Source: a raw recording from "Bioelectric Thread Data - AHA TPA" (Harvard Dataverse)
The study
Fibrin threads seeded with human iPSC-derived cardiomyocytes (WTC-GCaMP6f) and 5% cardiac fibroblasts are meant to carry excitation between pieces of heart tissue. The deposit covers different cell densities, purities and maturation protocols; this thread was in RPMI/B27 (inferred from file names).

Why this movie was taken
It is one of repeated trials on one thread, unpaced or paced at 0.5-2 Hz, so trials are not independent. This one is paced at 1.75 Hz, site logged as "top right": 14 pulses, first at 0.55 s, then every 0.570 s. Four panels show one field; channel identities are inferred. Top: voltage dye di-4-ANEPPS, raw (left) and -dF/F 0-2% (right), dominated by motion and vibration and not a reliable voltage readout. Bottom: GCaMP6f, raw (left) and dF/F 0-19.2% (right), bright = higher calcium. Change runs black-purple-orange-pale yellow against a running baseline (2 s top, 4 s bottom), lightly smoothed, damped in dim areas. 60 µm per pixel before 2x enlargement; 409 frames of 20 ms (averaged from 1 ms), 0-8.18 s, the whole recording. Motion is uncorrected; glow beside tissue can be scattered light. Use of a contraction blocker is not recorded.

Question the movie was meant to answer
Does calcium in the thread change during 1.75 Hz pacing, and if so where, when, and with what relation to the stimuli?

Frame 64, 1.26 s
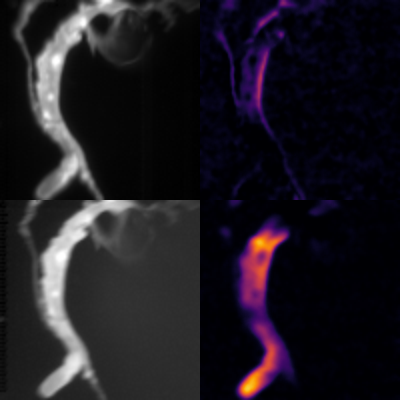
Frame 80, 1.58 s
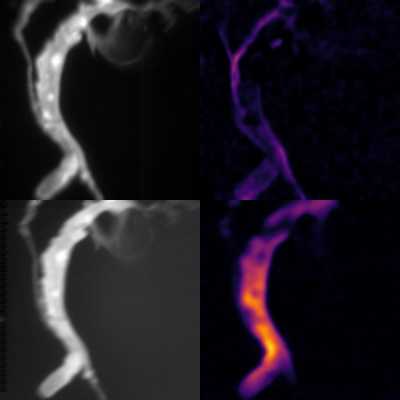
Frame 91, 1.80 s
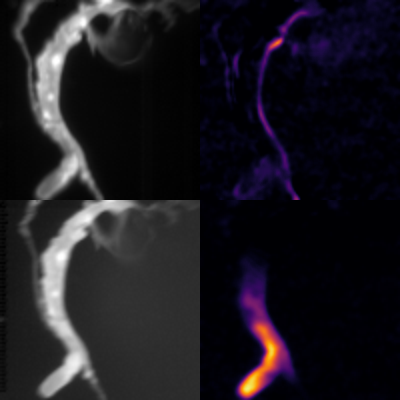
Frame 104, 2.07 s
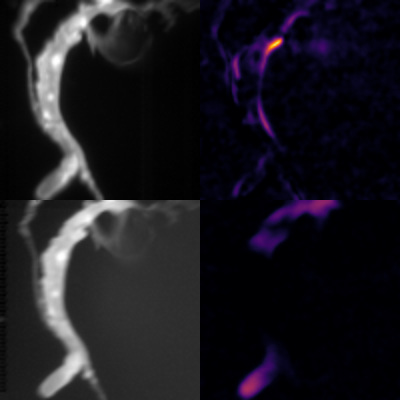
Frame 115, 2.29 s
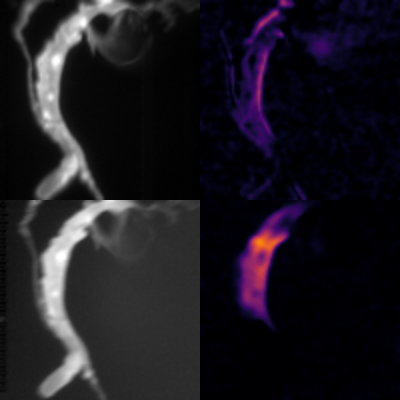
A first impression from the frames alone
Gap drops two beats in groups of unequal length, then passes eight in a row at unchanged pacing. Frames: arm responses to the 1.12 and 2.83 s pulses never relight the bend, and all eight from the 3.40 s pulse onward cross. The opening frames already hold one wave in the middle, then bend rises near 0.42 and 1.06 s, so at least three crossings preceded the first drop, two preceded the second, and eight or more followed. That is not a fixed 3:2 cycle. Notes: pulse-to-bend delay was about 0.5 s just before each drop, but 0.48 s for the comparable beat after 3.97 s, after which delays shortened to about 0.43 s. Inference: the link sits so near threshold that a few tens of ms of recovery may decide failure or 1:1, with slow adaptation of action potential duration or excitability tipping it over. Wenckebach block is well known; recovery from it without a rate change is the unusual part.

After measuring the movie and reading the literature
Paced heart thread drops beats, then stops dropping
At an unchanged pacing rate, a weak spot near the top of one lab-grown heart-muscle thread repeatedly lost beats, each lost wave reaching a little further than the last, until one got through and every later beat in the 8 s recording also passed.

A thread meant to carry the heartbeat must pass every beat. This one, paced at 1.75 Hz from its top end, at first did not. What cannot be tested here comes first: there is no usable voltage signal, no longer train, no start from a timed rest and only one thread, so the cause remains inference.

The strand above a shoulder about 1.5 mm along the imaged path answered every stimulus, but the waves of the 1.12 and 2.83 s pulses died at the shoulder. Before each loss the crossing slowed from 0.10-0.13 s to 0.20 s: the Wenckebach pattern. From the 3.40 s pulse on, 8 of 8 crossed, seven of them reaching the tip before the record ended. The observation holds; the first reader's 'bend' timings fit tissue just below the shoulder.

The input did not change: lag to the upper strand stayed at 0.18-0.20 s. At 1 Hz 8 of 8 beats passed without slowing, so the failure depends on rate. A second 1.75 Hz trial on the same thread gave three drops at the same place, then only passes. It is a repeat, not an independent sample.

Two measurements add to the first report. First, lost waves activated more of the shoulder each time: 95 then 245 pixels here, and 82, 179, 226 in the sibling, against about 810 for the wave that crossed. This holds at all three thresholds, without a centreline; depth along a line mostly agrees but often ties, and reverses in 3 of 60 settings for the sibling. Second, the first third beat to cross did so slowly (0.221 s) and evoked a short calcium response (0.31 s); the next wave, after an equally short interval, crossed faster (0.176 s). Allowing for calcium duration separates 5 failures from 2 marginal successes in 12 of 12 settings, recovery interval alone in 6 of 12.

Some results go against a simple reading. The calcium rule does not extend to second beats, main durations hardly shorten, and a few per cent of shortening also occurs at 1 Hz. Five failures and margins near 10 ms on 20 ms frames leave chance flipping between two stable rhythms possible.

Frame averaging blurs timing by less than the 0.1 s delay changes and cannot create a missing wave. Projection could hide a deeper path, but not beats lost all the way to the tip. Motion is at most 0.05 pixel at the shoulder.

No paper accompanies the dataset and its record does not mention this. Optical mapping of rabbit AV node is the nearest opened work. My ten searches found no report of graded recovery in an engineered thread, but the principle is familiar. Longer trains from a timed rest, read at 1 ms, would separate adaptation from bistability.

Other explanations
1. Bistable 3:2 and 1:1 rhythms flipped by noise, without slow adaptation: about 20%. FOR: recovery intervals of passes and failures lie within about 15 ms and overlap in 6 of 12 settings. AGAINST: ordered depth in 2 of 2 trials (chance of both orders about 1/12 by my own calculation, so weak). Not excluded; it may also be the holding mechanism.

2. Stimulus strength or timing changed near 3.4 s: <3%. Recorded trigger is regular (metadata); top lag is constant across the switch.

3. Illumination or dye effect through the recording: about 5%. AGAINST: no drift of shoulder delay at 1 Hz. FOR: top lag drifts 0.113 to 0.130 s there, and both same-rate records end in 1:1.

4. Motion, bleaching, averaging or display: <2%.

5. Random drops: about 3%. All 5 follow a slowed beat; none in the last 3-5 s of either record.

6. Source-sink load as the reason for the site: open, not a rival for timing. Projected width rises from about 0.5 to 0.7 mm near s = 1.3-1.4 mm; poor coupling or a scar fit equally.

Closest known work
Nearest: PMC10154624 (passages opened), optical mapping of rabbit AV node. Same: delay grows beat by beat at constant pacing until a beat fails, and failure site can differ between beats. Differs: native AV node, voltage dye; the passages read do not describe return to 1:1 at unchanged rate. What is left as new: ordered deepening of lost waves followed by 1:1, in an engineered human thread.

PMC3630331 (passages opened): paced canine ventricle; responses depend on pacing history, with discussion of memory and multistability. Alternans, not block at a weak link.

PMC5832261 (not opened, abstract only): computed short-term action-potential memory and restitution, the proposed mechanism; no propagation.

PMC6864514 (passages opened): engineered source-sink mismatch with pacemaker spheroids; no Wenckebach passage returned.

PMC10528042 (passages opened): fibrin fibres with iPSC cardiomyocytes intended for AV block; passages concern beating frequency.

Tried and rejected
Fixed 3:2 throughout: rejected for the main movie; 013 runs three 3:2 groups, then 1:1. Block in the mid-thread dim zone (s about 4.2 mm): rejected for the drops, though the spontaneous beat in 000 crosses that zone with a delay of about 0.3 s, so it is a second weak place. Recovery interval alone as the pass/fail rule: separates in 6 of 12 settings only. Centreline depth alone: sensitive to placement (ties common; 3 reversals of 60 in 013; main at threshold 0.15 gives 1.74 for the second drop in a check but 1.29 with the extra smoothing), so replaced by pixel area. Un-interpolated calcium durations: replaced. Linear detrending: no material change. Voltage panel not used for timing. Pacing before the record is unknown: the tip wave at 0.07 s, if from a -0.59 s pulse, lags 0.66 s like a rested beat (0.64 s at 1 Hz), hinting that 1.75 Hz pacing had begun shortly before. No model was run.

